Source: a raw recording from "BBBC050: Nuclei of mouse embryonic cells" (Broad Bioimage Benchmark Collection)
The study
The dataset holds 3D fluorescence time-lapses of 15 live early mouse embryos, imaged from the fertilized egg towards the blastocyst and published as a benchmark for nucleus segmentation. Eleven embryos carry H2B-mRFP1 and four H2B-mCherry; "train" and "test" name these two sets, not treatments.

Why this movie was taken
It is one embryo of the H2B-mRFP1 set, with no recorded treatment or stimulus, and was not chosen for a particular event. Grey is histone H2B-mRFP1, which marks chromatin, including that of any polar bodies; cell outlines are not labelled. IX71 microscope, 20x oil lens. Each frame is a maximum projection of 51 planes 1.75 µm apart, so nuclei at different depths can overlap. Field 102 x 99 µm, 0.2 µm per pixel (enlarged 4x from 0.8 µm). The 11 frames are 8 h 20 min apart, 0 to 83 h 20 min after imaging began (times inferred from file names and the 10 min acquisition interval); time since fertilization is unknown. Whole divisions and movements can fall between frames, so single nuclei cannot be tracked reliably. Contrast is fixed (gamma 0.55, brightest spots clip), with light smoothing and no registration or bleaching correction.

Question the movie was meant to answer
How do the number, size, shape, brightness and arrangement of labelled nuclei compare from frame to frame, and how well can individual nuclei be told apart?

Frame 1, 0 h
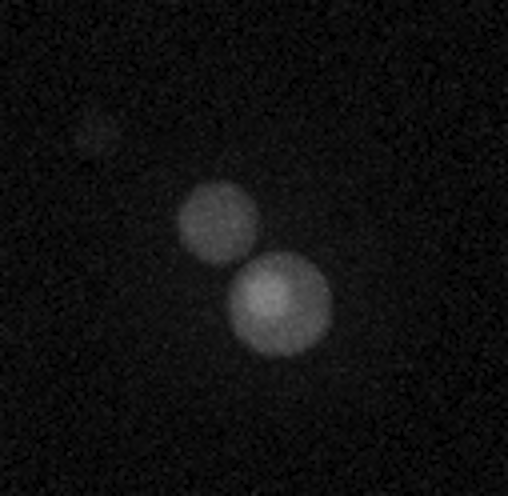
The system is a one-cell mouse embryo, and H2B-mRFP1 built into its chromatin shows where its genomes lie; the cytoplasm, cell membrane and zona pellucida are unlabelled. After fertilization the egg completes meiosis II and extrudes the second polar body, and the maternal and paternal chromatin are each wrapped in a separate pronucleus. In mouse zygotes generally, the pronuclei swell, replicate their DNA and move toward the centre, then break down without fusing at the first mitosis. Cleavage then divides the egg into smaller cells with little overall growth, and later the blastocyst forms. This untreated series follows how labelled nuclei change in number, size and packing along that route.

The embryo is now most likely a zygote in interphase, with two smooth, round pronuclei about 16 and 21 µm across lying side by side, and no condensed chromosomes. The larger is probably paternal, as is usual in mouse, but size alone cannot prove it. Within it, a patch about 8 µm wide is roughly twice as bright as the rest. This is probably H2B in or around a nucleolar precursor body: small precursor bodies in mouse pronuclei fuse into a single large one (PMC6101414), and three other embryos of this set show a similar patch in the larger pronucleus. A faint, separate spot, far dimmer than either pronucleus, is probably a polar body with little label. Dim, even signal elsewhere suggests decondensed chromatin and perhaps reporter still accumulating.

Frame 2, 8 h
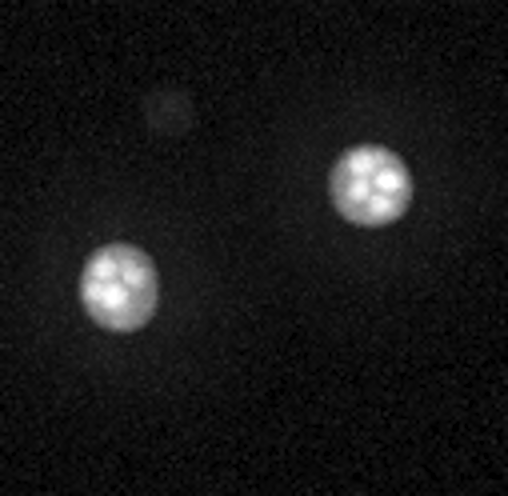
The embryo has most likely completed its first cleavage between frames and is now two cells in interphase, each with one round nucleus. The nuclei are similar in size, about 16 µm across, and their centres lie roughly 54 µm apart, compared with 20 µm for the pronuclei. Pronuclei normally converge before mitosis, so separation without division is unlikely, though the spindle and furrow were not seen.

H2B-mRFP1 is much brighter. Nuclear volume has changed too little to explain this, so the reporter has probably kept accumulating and entering chromatin, partly by incorporation during DNA replication. Each nucleus now has several bright foci, 4–5 µm wide. They are probably H2B-rich heterochromatin around nucleolar precursor bodies, or label within those bodies; the projection cannot separate these. Their size suits precursor bodies, whose median volume at the early two-cell stage is about 29 µm³, equivalent to a sphere nearly 4 µm across (PMC3517311). The faint separate body remains dim, as expected of a polar body that takes up little reporter.

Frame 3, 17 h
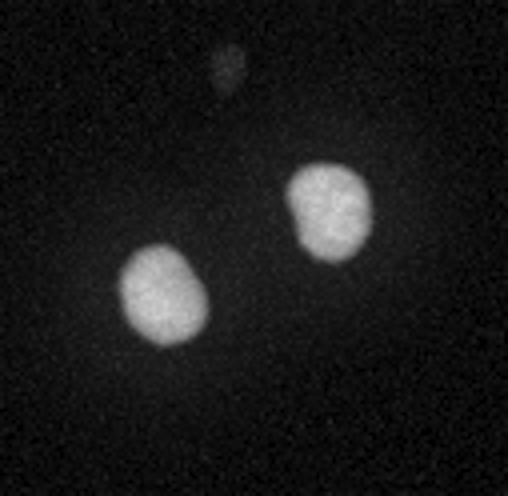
The embryo is still at the two-cell stage, with both nuclei in interphase. This fits mouse, whose second cell cycle generally lasts about 20 hours with a long G2, though a delay or arrest cannot be excluded yet. Both nuclei have enlarged from round to oval, about 16–17 by 20 µm, as expected if they keep importing protein after DNA replication. Each is flattened or slightly indented on the side facing its sister, perhaps from cytoskeletal forces.

H2B-mRFP1 is now almost even: the bright foci are gone from both nuclei, while the chromatin between them is as bright or brighter. The label has therefore probably redistributed rather than been lost. Late two-cell heterochromatin usually gathers into chromocentres, so dispersal favours excess H2B held in nucleolar precursor bodies and later released. Major genome activation normally occurs at this stage, but the reporter cannot show it.

The nuclei are now about 37 µm apart, through migration, embryo tilt or both; the faint probable polar body has also shifted.

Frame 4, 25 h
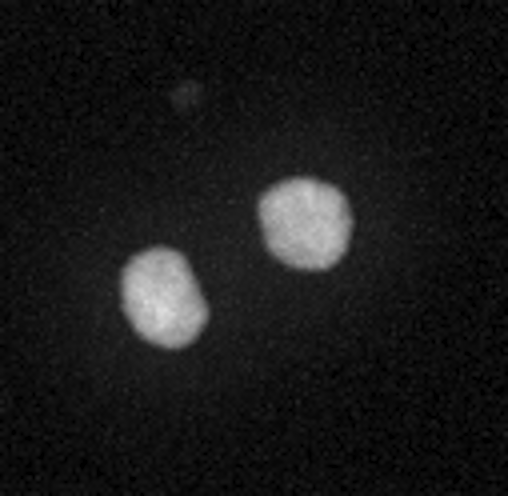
The embryo remains at the two-cell stage, with both nuclei still in interphase: their outlines are intact and H2B-mRFP1 shows no condensed chromosomes. The cells have now held this state for at least 17 h, which fits the long G2 of mouse two-cell embryos, so this alone is not evidence of arrest.

One nucleus has become rounder, about 19.5 by 17.5 µm, and slightly larger in projection; it may have grown, or simply turned. Its sister keeps its oval size but is more clearly indented on the side facing the other cell, possibly where cytoskeleton presses on the envelope. The label stays even and about as bright, so the reporter no longer shows its earlier large rise; synthesis may be balancing dilution and bleaching.

The nuclei now lie about 32 µm apart, by migration or embryo rotation. The probable polar body has shifted about 10 µm and looks smaller and fainter, consistent with degeneration or a changed orientation.

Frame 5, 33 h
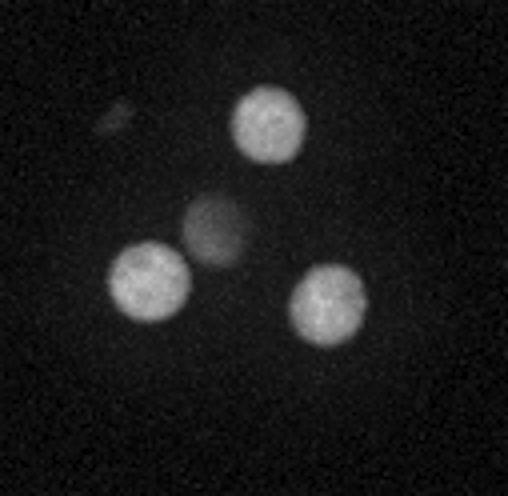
The embryo has most likely reached the four-cell stage, with both two-cell blastomeres dividing between frames: two large nuclei have been replaced by four smaller, round ones. This rules out the permanent two-cell arrest left open earlier, though the spindles were not seen. All four nuclei show smooth outlines and no condensed chromosomes, so the cells are in interphase.

The three bright nuclei are about 15–16.5 µm across, against 16–20 µm before. Cleavage splits cytoplasm without growth, and smaller cells generally build smaller nuclei. The earlier indentations are gone, as expected when envelopes reform around separated chromosomes. H2B-mRFP1 is about a fifth dimmer in even the brightest nuclei, so its concentration has begun to fall. Four nuclei of this size together hold more volume than the two before, so dilution of a similar pool could account for most of this, with bleaching possible.

The bright nuclei lie 36–40 µm apart, with a dimmer, blurrier one between them in projection. It is probably at another depth, lost to scattering or the stack edge, as in a tetrahedral four-cell embryo; lower label or damage is possible. The faint probable polar body persists, shifted and elongated.

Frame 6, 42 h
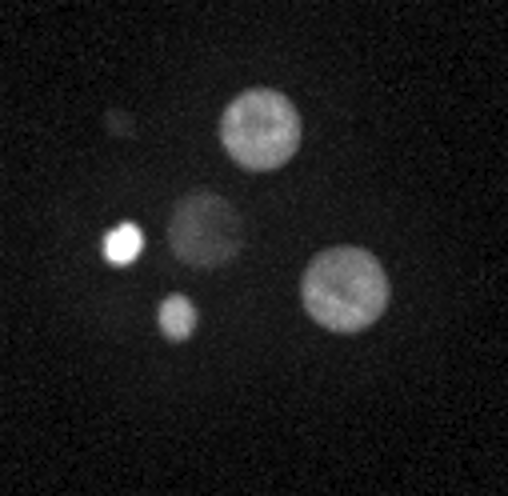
The embryo is probably passing from four to five cells: one blastomere has just segregated its chromosomes while the other three remain in interphase. Its single nucleus is replaced by two compact bodies about 8–10 µm long and 18 µm apart, and their midpoint falls almost where that nucleus lay. This fits two daughter chromatin masses in late anaphase or telophase, though the spindle and furrow were not seen. Such asynchrony is normal, as mouse blastomeres cycle independently.

One mass is notched and bright enough to clip, as expected of packed H2B-mRFP1; its sister is much dimmer. Depth or orientation could explain this, but unequal segregation or pyknosis cannot be excluded.

The other three nuclei have grown by about 1–2 µm, as interphase import would produce. The two bright ones are about a fifth dimmer and patchier, with nucleoli perhaps excluding chromatin. Their volume has risen by roughly a quarter to a third, so swelling alone could dilute the label this much. The central nucleus stays dim, and the probable polar body is smaller and a little fainter.

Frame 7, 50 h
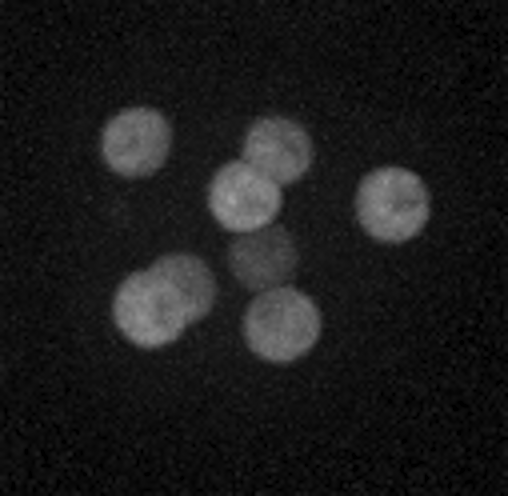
The embryo has most likely reached the eight-cell stage: eight round nuclei are now visible, so the three blastomeres still in interphase at 42 h probably divided between frames. All eight have smooth outlines and dispersed chromatin, as expected of interphase. No compact or clipped mass remains, so both daughters of the earlier division probably decondensed into ordinary nuclei, which weakens pyknosis as the reason one looked dim.

The nuclei are about 13.5–15.5 µm across, against 16–18 µm for the bright four-cell nuclei, as cleavage keeps partitioning the cytoplasm. Darker patches are probably nucleoli. H2B-mRFP1 is clearly dimmer, by roughly a third in the bright nuclei. Eight nuclei of this size hold about a third more volume than the four-cell nuclei did, so the label is probably being diluted, with bleaching a possible addition.

Brightness is graded, with one nucleus very dim and another intermediate; this suits depth in a three-dimensional cluster, though unequal label is possible. Two pairs overlap in projection but remain distinguishable. The probable polar body is barely detectable. Compaction usually begins at this stage, but unlabelled membranes hide it.

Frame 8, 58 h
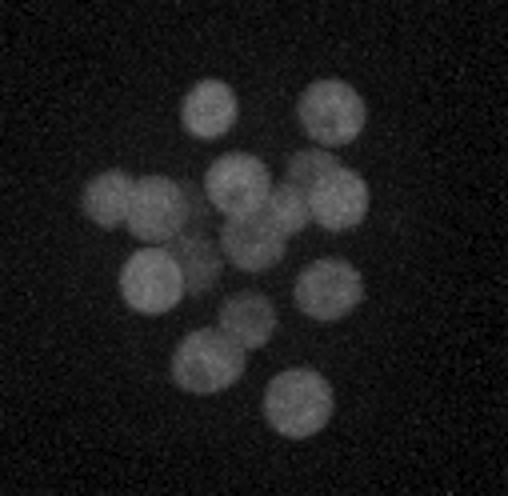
The embryo has most likely reached about the 16-cell stage, with most or all eight-cell blastomeres dividing between frames: 15 nuclei can be told apart, and a very faint patch beside the left-hand group may be a sixteenth, deeper one. All have smooth outlines and dispersed chromatin, so the visible cells are in interphase.

The nuclei measure about 11–14.5 µm across, down from 13.5–15.5 µm, as cytoplasm is divided further without growth. The wider size range may reflect asynchrony, with smaller nuclei more recently reformed. H2B-mRFP1 is dimmer in most nuclei, probably through dilution and bleaching outpacing new synthesis; depth adds to the differences.

In mouse generally, this division creates the first inner cells, which later favour inner cell mass, while polarised outer cells favour trophectoderm. Several nuclei crowd centrally, but the projection cannot show which cells are enclosed, and overlap now makes some hard to separate. The probable polar body can no longer be identified.

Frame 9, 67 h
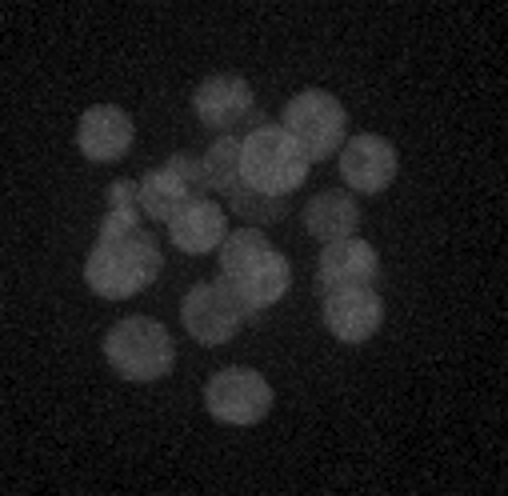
The embryo has probably begun its fifth round of cleavage, with some but not all cells dividing between frames: about 20–24 nuclei can now be told apart, against 15 or 16 before. A count between 16 and 32 fits the asynchronous divisions already seen, though overlap makes it a minimum. Most nuclei are still smooth and round, about 11–14 µm across, so they are in interphase.

Two small, touching bodies at the left edge, about 5–7 µm wide, stand out. They may be recently separated daughter chromatin, but they lack the brightness expected of tightly packed H2B-mRFP1; a narrow or partly hidden nucleus, a polar body or nuclear fragments are alternatives.

H2B-mRFP1 has dimmed clearly, even in separate, unobstructed nuclei, so dilution and bleaching probably outpace synthesis. The nuclei still span about 64 by 71 µm. Blastocoel formation generally begins around the 32-cell stage, but no large nucleus-free cavity is evident; a small one could be hidden by the projection.

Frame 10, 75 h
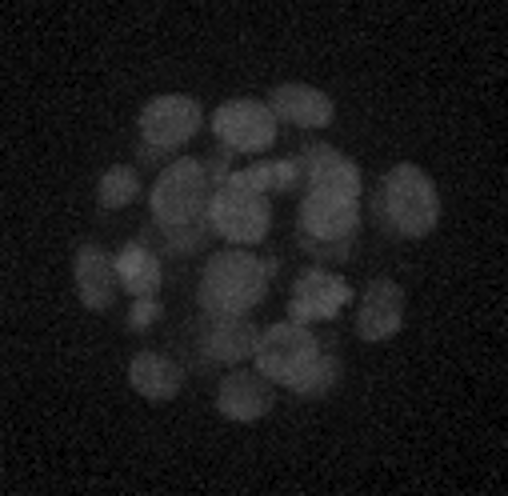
The embryo is probably near the 32-cell stage, as more blastomeres have divided between frames: at least 24–28 labelled bodies can be told apart, although dim, deeper nuclei overlap and some small bodies may be fragments.

Several peripheral nuclei are now oval, about 8.5–11.5 by 13–15 µm, with their long axes along the embryo's edge; most at 67 h were round. This suits outer cells flattening into trophectoderm, though a tilted view could contribute and no lineage marker is present.

One nucleus in the right half has a knobbly outline and coarse, slightly brighter chromatin, possibly condensing for mitosis. A lobed band, about 13 by 5.5 µm, near the centre could be chromosomes seen edge-on, but lacks the expected brightness, so fragmentation or overlap is possible. On the left, a compact nucleus with a bright focus beside a 6 µm body could be late mitosis or a dying cell.

The nuclei now span about 74 by 68 µm, against 64 by 71 µm before, so the cluster has changed outline without covering more area. That, and the lack of any clear gap among the nuclei, gives no sign yet of a swelling blastocoel.

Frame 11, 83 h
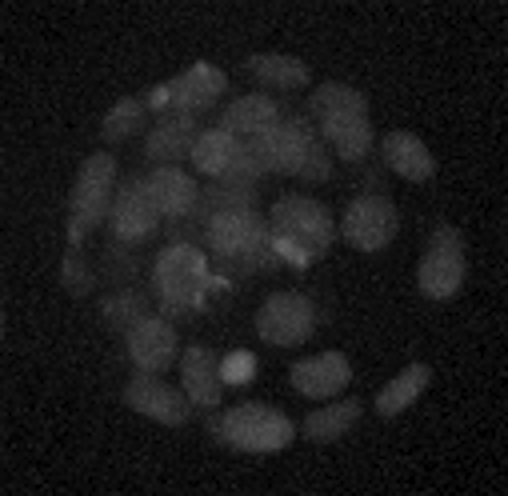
The embryo has probably begun forming a blastocyst, opening a fluid-filled blastocoel off-centre. The nuclei now span about 81 by 81 µm, against 74 by 68 µm, and a nucleus-poor space roughly 20 µm wide has opened in the right half, bordered by thin, curved-in-line peripheral nuclei. In mouse generally, outer trophectoderm cells pump sodium inward and water follows behind tight junctions; the fluid itself is unlabelled here.

Several edge nuclei are now narrow ovals, one about 6 by 12.5 µm, strengthening the reading of stretched trophectoderm. Nuclei crowd on the opposite side, perhaps including inner cell mass, but overlap hides which are enclosed. At least 30 bodies can be told apart, suggesting some further division.

A bright 4 by 8 µm bar beside the space, nearly twice as bright as ordinary nuclei, may be an edge-on metaphase plate; it is short and brightest at its ends, so condensed fragments are possible. A smooth, bright body about 6 µm across could be pyknotic or late mitotic chromatin. Spiky pieces near another nucleus, and two compact spots about 3 µm wide by an edge nucleus far from the space, may be fragments or condensed chromatin.

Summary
A mouse embryo cleaves one egg into ever smaller cells with little overall growth, then outer cells flatten and build a fluid-filled blastocyst. Here H2B-mRFP1 followed the chromatin of one embryo along that route. It began as a probable zygote with two pronuclei (0 h). By 8 h it had two nuclei, which stayed in interphase in every frame to 25 h, as the long mouse two-cell G2 would predict. There were four nuclei at 33 h, then one blastomere dividing ahead of the others at 42 h, eight nuclei at 50 h, 15–16 at 58 h, about 20–24 at 67 h, at least 24–28 bodies at 75 h and at least 30 at 83 h. Nuclei shrank as cytoplasm was partitioned. The reporter brightened sharply by 8 h, probably through accumulation, and dimmed steadily from 33 h, probably through dilution into a growing total nuclear volume and later also bleaching or loss. From 75 h, edge nuclei became oval, and by 83 h an off-centre nucleus-poor space had opened, probably the blastocoel. Most divisions fell between frames and are inferred from counts.

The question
The movie answers it partly. Counts are clear from 0 to 50 h, nearly complete at 58 h, and only minimum estimates from 67 h. Interphase nuclei fell from 16–20 µm across in two-cell frames to about 11–14 µm at 67 h, then many became elongated (75–83 h). Brightness peaked in the two-cell frames; compared with 17 h, the brighter interphase nuclei were about a fifth dimmer at 33 h, less than half as bright at 50 h and about a tenth as bright at 83 h. Compact chromatin at 42, 75 and 83 h stood out above this trend. Nuclei went from well separated to a crowded cluster, then to a wider ring with an off-centre gap. Individual nuclei are easily told apart through 42 h, with minor overlap at 50 h. Later, overlap, low signal and depth merge them, and the projection hides inner and outer position.

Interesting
1. A bright H2B patch lay in the larger pronucleus at 0 h, and bright foci filled both nuclei at 8 h but were gone by 17 h. Three other embryos of the set show a similar pronuclear patch, and one shows the same foci, so this is not peculiar to one embryo. Nucleolar precursor bodies may hold excess histone and release it before or during major genome activation; they persist through the late two-cell stage (PMC3517311), so their disappearance need not be the cause. Confidence is moderate for the location, low for release. Test by co-imaging a nucleolar marker and a DNA dye, with FRAP on the foci.

2. At 42 h, two probable sister chromatin masses differed greatly in brightness. Depth or orientation is the likeliest cause; unequal chromosome segregation is possible. All eight nuclei at 50 h looked normal, so I am fairly sure neither mass was dying, but not that segregation was equal. Test by summing intensity through the original z-stack at 10-min intervals, and with kinetochore labelling or single-cell sequencing.

3. At 83 h, a smooth, bright body about 6 µm across, spiky chromatin pieces and two compact 3 µm spots appeared among ordinary nuclei. They could be apoptotic cells, which mouse blastocysts commonly contain, mitotic chromatin, or damage from imaging. Confidence is low. Test with intervening frames, cleaved caspase-3 and phospho-histone H3 staining, and unimaged control embryos.

